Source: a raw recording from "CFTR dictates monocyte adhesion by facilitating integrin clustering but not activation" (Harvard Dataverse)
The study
The authors examine how the chloride channel CFTR, which is mutated in cystic fibrosis, affects monocyte adhesion and the integrins involved. In this assay, monocytes are recorded under flow with or without the chemokine CCL2 and with 0, 10 or 50 uM CFTR inhibitor, on three experiment days.

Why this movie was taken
It is one of many fields collected to compare these conditions; this one has no inhibitor and no CCL2 (the latter inferred from folder and sheet labels). The paper describes a chamber coated with P-selectin and ICAM-1. The cell source is not recorded for this assay (other folders use human blood monocytes). Greyscale is transmitted light with DIC-like relief; nothing is fluorescently labelled, so integrins cannot be seen. Dark bands at top and bottom appear to be channel walls. Flow is right to left (inferred). 512 x 512 px, about 0.97 um per pixel (inferred); 30 raw frames 0.1 s apart (rate inferred), 0 to 2.9 s, without registration or shading correction. Shear stress and time since flow began are unknown. 'Adherence' names the assay, not each cell's behaviour. The field was not chosen for its content and may be uneventful.

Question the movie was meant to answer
How do untreated monocytes behave on this surface under flow, as a comparison for CCL2 and CFTR inhibitor?

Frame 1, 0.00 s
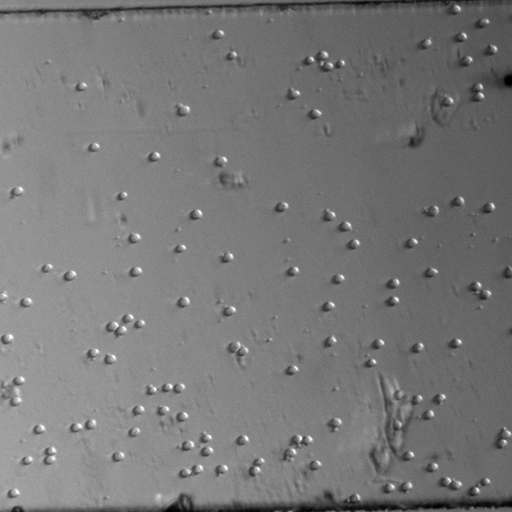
Monocytes in this chamber are set against a stripped-down vessel wall: P-selectin to catch them, ICAM-1 to hold them, and flow pulling them downstream. In other work, PSGL-1 on the monocyte forms brief catch bonds with P-selectin, so cells tether and roll. A chemokine such as CCL2, acting through CCR2, can then activate β2 integrins (LFA-1, Mac-1) through talin and kindlin, and ICAM-1 binding arrests the cell. Selectin binding is itself a second trigger: in neutrophils, P-selectin engagement extends nearby β2 integrins within a second (PMC9692129), and transient integrin–ICAM-1 contacts slow rolling (PMC9564206). Here there is neither CCL2 nor CFTR inhibitor, so the field tests baseline capture: how many cells hold, roll or let go with selectin bonds plus whatever integrin activity those bonds or the resting cell supply.

About 110 cells already lie on the surface, mostly singly, with some pairs and small clusters that could reflect cell-cell contact or capture of one cell beside another. Nearly all are compact and round, about 10 µm across, without a spread lamella or elongated front, so they have not visibly begun spreading or crawling. Small bodies beside several cells are possibly platelets, blebs or debris. Roundness fits both rolling and freshly arrested cells, and one frame cannot separate them; displacement over the next three seconds should.

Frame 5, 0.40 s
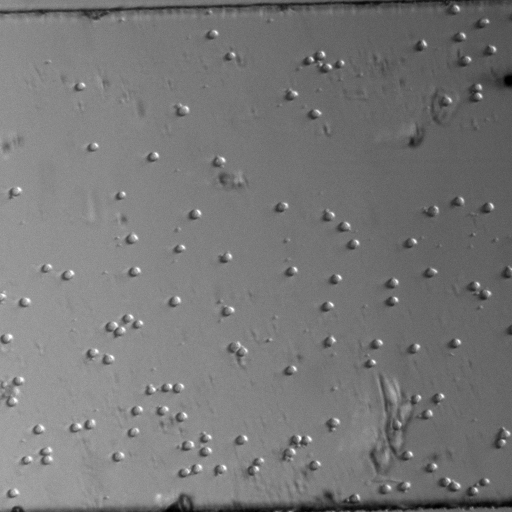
Most monocytes are held on the surface but not locked to it: they are creeping downstream, which fits rolling on short-lived selectin bonds. Many advance only about 0.5–2 µm in 0.4 s, a few µm/s at the inferred frame rate, while surface marks stay put, so the drift is the cells' own. About one in seven does not measurably move; those could be arrested or between bond ruptures.

One monocyte lets go entirely. A cell sitting over the large fixed debris at 0.00 s is gone by 0.10 s, and a faint streak begins at its position and crosses downstream over the next two frames at roughly 2 mm/s, hundreds of times faster than the creeping cells. That contrast shows how much drag the surface bonds carry on the cells that stay.

Others go faster without leaving. One isolated cell holds for 0.1 s, then moves about 8 µm in the next 0.3 s. Its image softens partway, perhaps because it lifts slightly or blurs with motion, which suggests that its load-bearing tethers broke faster than new ones formed; in neutrophils on P-selectin, breaking of a single tether produces such a forward jump (PMC4928115). In a touching pair lower in the channel both cells pause and then shift together, by about 4 and 3 µm, so they are probably coupled or sharing drag.

The cells stay round throughout. Without CCL2, P-selectin–PSGL-1 bonds probably dominate, but integrin binding to ICAM-1 could also slow some cells.

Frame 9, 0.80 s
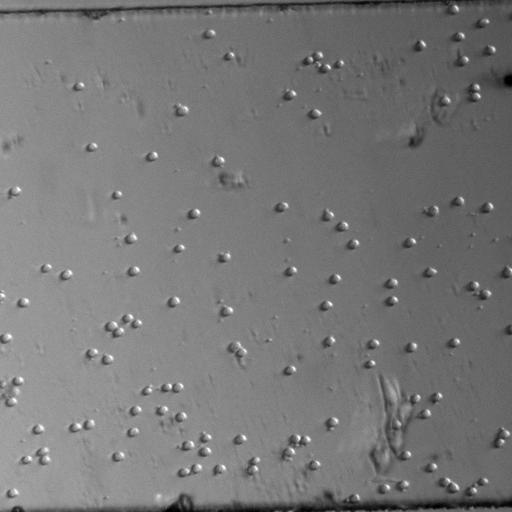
The monocytes keep creeping under bond control, and no cell visibly joins or leaves the surface. Most again advance only about 0–2 µm, and several beside faster cells do not measurably move, so adhesion varies from cell to cell under nearly the same flow. That probably reflects how many PSGL-1–P-selectin bonds each cell carries, with resting integrin or uneven coating as alternatives. A faint long streak crosses the upper channel by 0.5 s, probably an unbound cell in the stream, and it is not caught.

The fastest cells cover roughly 4 µm; one isolated mid-channel cell does so in fairly even steps, near 10 µm/s at the inferred frame rate. Steady travel suggests new bonds form about as fast as trailing ones break, unlike the earlier hold-and-jump.

Contact does not always couple neighbours. Near the lower wall, one cell advances about 4 µm past an almost stationary partner, and one member of a four-cell cluster shifts by nearly 2 µm while its neighbours barely move. Contact in those places does not visibly restrain the cells over 0.4 s, so the coupling suggested earlier is not general. Cells remain round, with no visible spreading.

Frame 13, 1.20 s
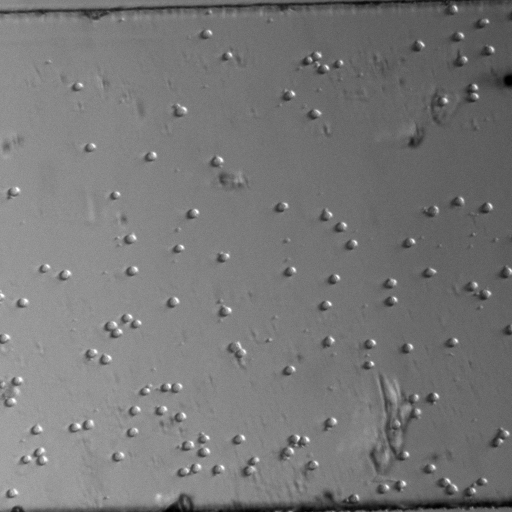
Bond failure and recapture now look like one event in a single monocyte. A cell just upstream of the large fixed debris holds almost still until about 1.0 s, smears at 1.1 s, and is sharp again by 1.2 s, roughly 7–8 µm downstream. Its load-bearing tethers probably ruptured, freeing it briefly before new P-selectin bonds caught it. It stops close to the debris, so an obstacle or disturbed local flow could also have slowed it.

At least two unbound bodies, probably monocytes, streak past near the upper wall between 1.0 and 1.2 s at roughly 2.5–3 mm/s without being caught, so passing over this surface does not ensure capture; how high above it they travel is not known.

Elsewhere monocytes keep the slow creep of about 0–2 µm in 0.4 s, and a few advance 3–4 µm in smaller steps. Several still do not measurably move, even with no chemokine added, so resting integrin or unusually durable selectin bonding remains possible. In one touching pair near the lower wall, one cell slides about 3 µm while its partner barely moves, and in another toward the upstream end the difference is about 1.5 µm against almost nothing, which again argues that each cell's own bonds to the surface largely set its motion. No attached cell is clearly lost, and all stay round.

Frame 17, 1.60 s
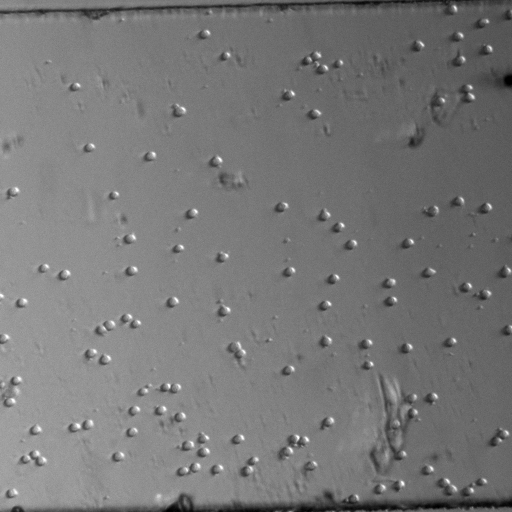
One monocyte's grip on the surface fails, yet it seems to stay tied to its neighbour. In the left-hand cluster of four, a cell beside its partner creeps until 1.4 s, blurs at 1.5 s, and is sharp again by 1.6 s, having travelled about 12–13 µm in those 0.2 s. Its spacing from the partner stays near one cell diameter as it swings round to the downstream side. That arc fits surface-bond rupture with a cell–cell tether, possibly L-selectin–PSGL-1, although recapture on P-selectin in the partner's lee would look similar.

A cell in a trio near the lower left makes a slower, smaller swing of about 4 µm around a partner. Cell–cell contact may therefore hold some cells while leaving others free: toward the upstream end, one cell moves about 6 µm away from a stationary neighbour.

Most others still creep 0–2 µm, some stay put, and none visibly spreads, consistent with selectin-dominated holding.

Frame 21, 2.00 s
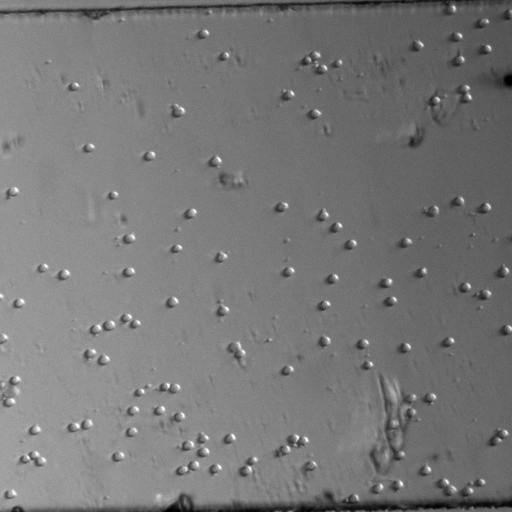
A monocyte loses its surface bonds and leaves its neighbourhood within 0.2 s. Alone upstream of a small cluster near the lower wall, it creeps until 1.7 s, smears downstream at 1.8 s, and by 1.9 s is a faint body with a streak ahead of it. At 2.0 s the streak continues about 100–200 µm farther downstream, so the cell has come free and is travelling at roughly 1 mm/s close to the surface, with no sharp recaptured cell along the way. Its last tethers probably ruptured one after another: the early smear is slow, and full speed comes only afterwards.

Another lower-channel cell blurs at 1.9 s but is sharp again at 2.0 s, about 7–8 µm downstream. Similar bond failure can thus end in release or rebinding, probably depending on whether new P-selectin bonds form in time. It slips in the same 0.1 s in which the freed cell goes by, within about two cell diameters, so a nudge from passing flow is possible; one coincidence cannot show it.

The cell that swung around its partner now creeps away, their centres separating from roughly 10 to 14 µm. That weakens my cell–cell tether reading, though a stretched or broken tether would fit. Most others still creep 0–2 µm and remain round.

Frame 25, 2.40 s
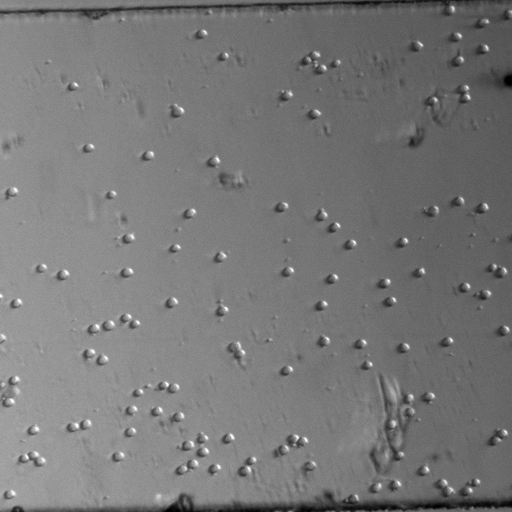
A monocyte joins the surface here, the first clear capture so far. At the upstream end of mid-channel, a sharp round cell appears by 2.2 s against the downstream side of an already held cell; it was absent at 2.1 s and moves only about 2 µm through 2.4 s. Its approach is not resolved, so it probably came in fast from the stream. The position fits secondary capture, in which an L-selectin–PSGL-1 bond with the held cell slows the newcomer until P-selectin bonds take over, as described for human monocytes (PMC6527602). Direct P-selectin capture in slower flow behind that cell is equally possible. Catching so quickly without CCL2 fits selectin bonds rather than chemokine-activated integrins.

The cell freed near the lower wall nearly gets caught. At 2.1 and 2.2 s it shows as a smear just downstream of a held cell, advancing only about 20–25 µm between frames, some five times slower than before. By 2.3 s it is a fast streak again, heading out of the field. It probably touched held cells, the wall or slow flow behind them, with bonds too few or too brief to stop it.

Most others creep 0–3 µm, and one near the lower wall closes about 5 µm toward its neighbour. None visibly spreads.

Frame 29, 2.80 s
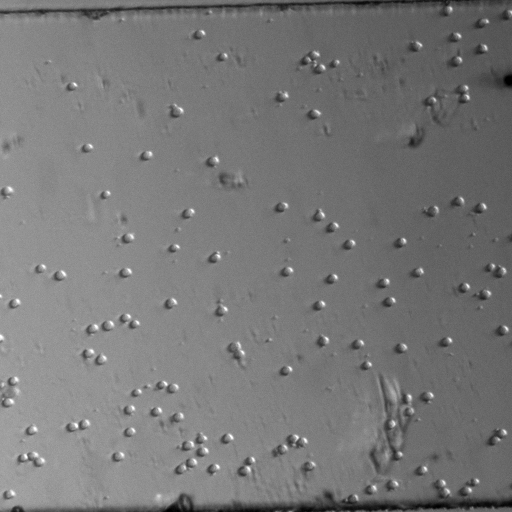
The monocytes are still held by bonds that slip and re-form, with no clear capture or release this time. An isolated cell left of mid-channel barely moves to 2.5 s, blurs at 2.6 s, and is sharp by 2.7 s about 4–5 µm downstream, where it stays. A cell farther downstream takes about 3 µm of its 5–6 µm in the first 0.1 s, then slows to a creep. Both fit a few load-bearing tethers breaking and new P-selectin bonds braking the cell. Near the lower wall, another covers about 3.5 µm in nearly even steps, with bond turnover probably better balanced.

A blurred body, probably one or more unbound cells, streaks along the upper wall from 2.4 to 2.7 s at nearly 2 mm/s and is not caught.

The newcomer caught by 2.2 s is still on the surface and has edged about 1–2 µm from its nearly still host, so surface bonds probably now carry much of its load.

Most others creep 0–3 µm and stay round. Untreated monocytes thus show mostly slow, intermittent rolling; three seconds is too short to tell whether the stillest cells are integrin-arrested or merely between slips.

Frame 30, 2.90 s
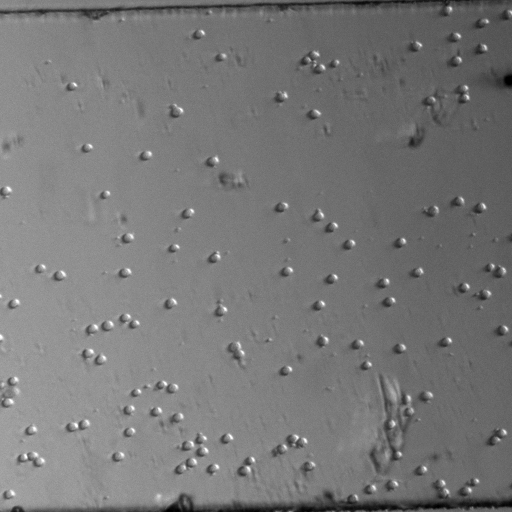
The monocytes keep their grip through this last 0.1 s: no cell visibly lets go or is caught within the field, and most move less than about 0.5 µm. A few still slip. One lower mid-channel cell and one near the upper wall each advance about 1.5 µm, while neighbours of the slipping mid-channel cell stay still. That fits individual bonds failing in one cell while others share the load, rather than a surge in flow, but steps this small are near the measurement limit. A dark edge newly visible at the upstream border may be another cell rolling into view.

The newcomer caught by 2.2 s remains attached, and no cell visibly spreads. The untreated baseline is therefore mostly slow, uneven rolling with rare loss and capture, probably selectin-dominated. Whether the stillest cells use resting integrin on ICAM-1 needs longer recording or integrin blockade.

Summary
Monocytes here hold to the wall against flow through bonds that keep breaking and re-forming. In other work, PSGL-1 on P-selectin supports such rolling, β2 integrins on ICAM-1 can slow it even without chemokine, and fully activated integrins produce firm arrest (PMC9564206); none was imaged. From 0 to 2.9 s most of about 110 cells crept downstream, the middle half by about 5–11 µm in total (median about 8 µm, near 2.7 µm/s at the inferred rate), and the fastest covered about 20 µm. About nine stayed put. Creep was broken by slips: one cell jumped 7–8 µm at 1.0–1.2 s, and another moved about 4–5 µm at 2.5–2.7 s, and both were then held again.

Two attached cells were released: one over the large debris between 0.00 and 0.10 s, and one near the lower wall at 1.7–2.0 s, which slowed beside held cells at 2.1–2.2 s before being swept on. One cell was caught beside a held cell by 2.2 s. Several unbound cells crossed as faint streaks at about 2 mm/s or more without being caught. Cells stayed round, without visible spreading.

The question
This movie answers the question partly. Untreated monocytes mostly remained attached but moved slowly and unevenly; a minority stayed stationary, and capture and release were rare. Comparing 0.00, 0.80, 1.60, 2.40 and 2.90 s shows the creep and the still cells; 0.00–0.20 s and 1.7–2.3 s show release, and 2.1–2.2 s shows capture. Two other untreated fields from the same day gave similar median advances (about 8 µm), so this field is not unusual. Selectin-dominated rolling, perhaps slowed by partly active integrin, is the likeliest explanation, but the movie shows displacement, not which molecules hold or whether cells truly rotate. Three seconds cannot separate lasting arrest from a long pause. One field, with unknown shear and time since flow began, cannot reveal what CCL2 or CFTR inhibition changes; matched fields and days are needed.

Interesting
1. A minority of monocytes stayed fixed without added CCL2, for example one isolated mid-channel cell that held from 0.00 to 2.90 s. P-selectin binding alone can extend β2 integrins in neutrophils (PMC9692129), so they could have partly active integrins, more PSGL-1 or stickier coating beneath them. The stillness is clear, its cause unknown. Minutes-long recording with β2-integrin or P-selectin blockade would separate these.

2. Some touching monocytes turned around a neighbour at nearly constant spacing, as in the left cluster (1.4–1.6 s) and the lower-left trio. Cell–cell tethers could do this, but so could flow pushing one cell around another. I am fairly sure of the motion, unsure of tethering. L-selectin blockade and faster imaging would test it.

3. A small body on one upper-left monocyte kept roughly the same side while the cell advanced about 6–7 µm. That cell may slide or be dragged rather than roll. The body sits near the axis a rolling cell would turn about, where it would move little anyway, so my confidence is low; surface-bound beads and higher magnification would show rotation.

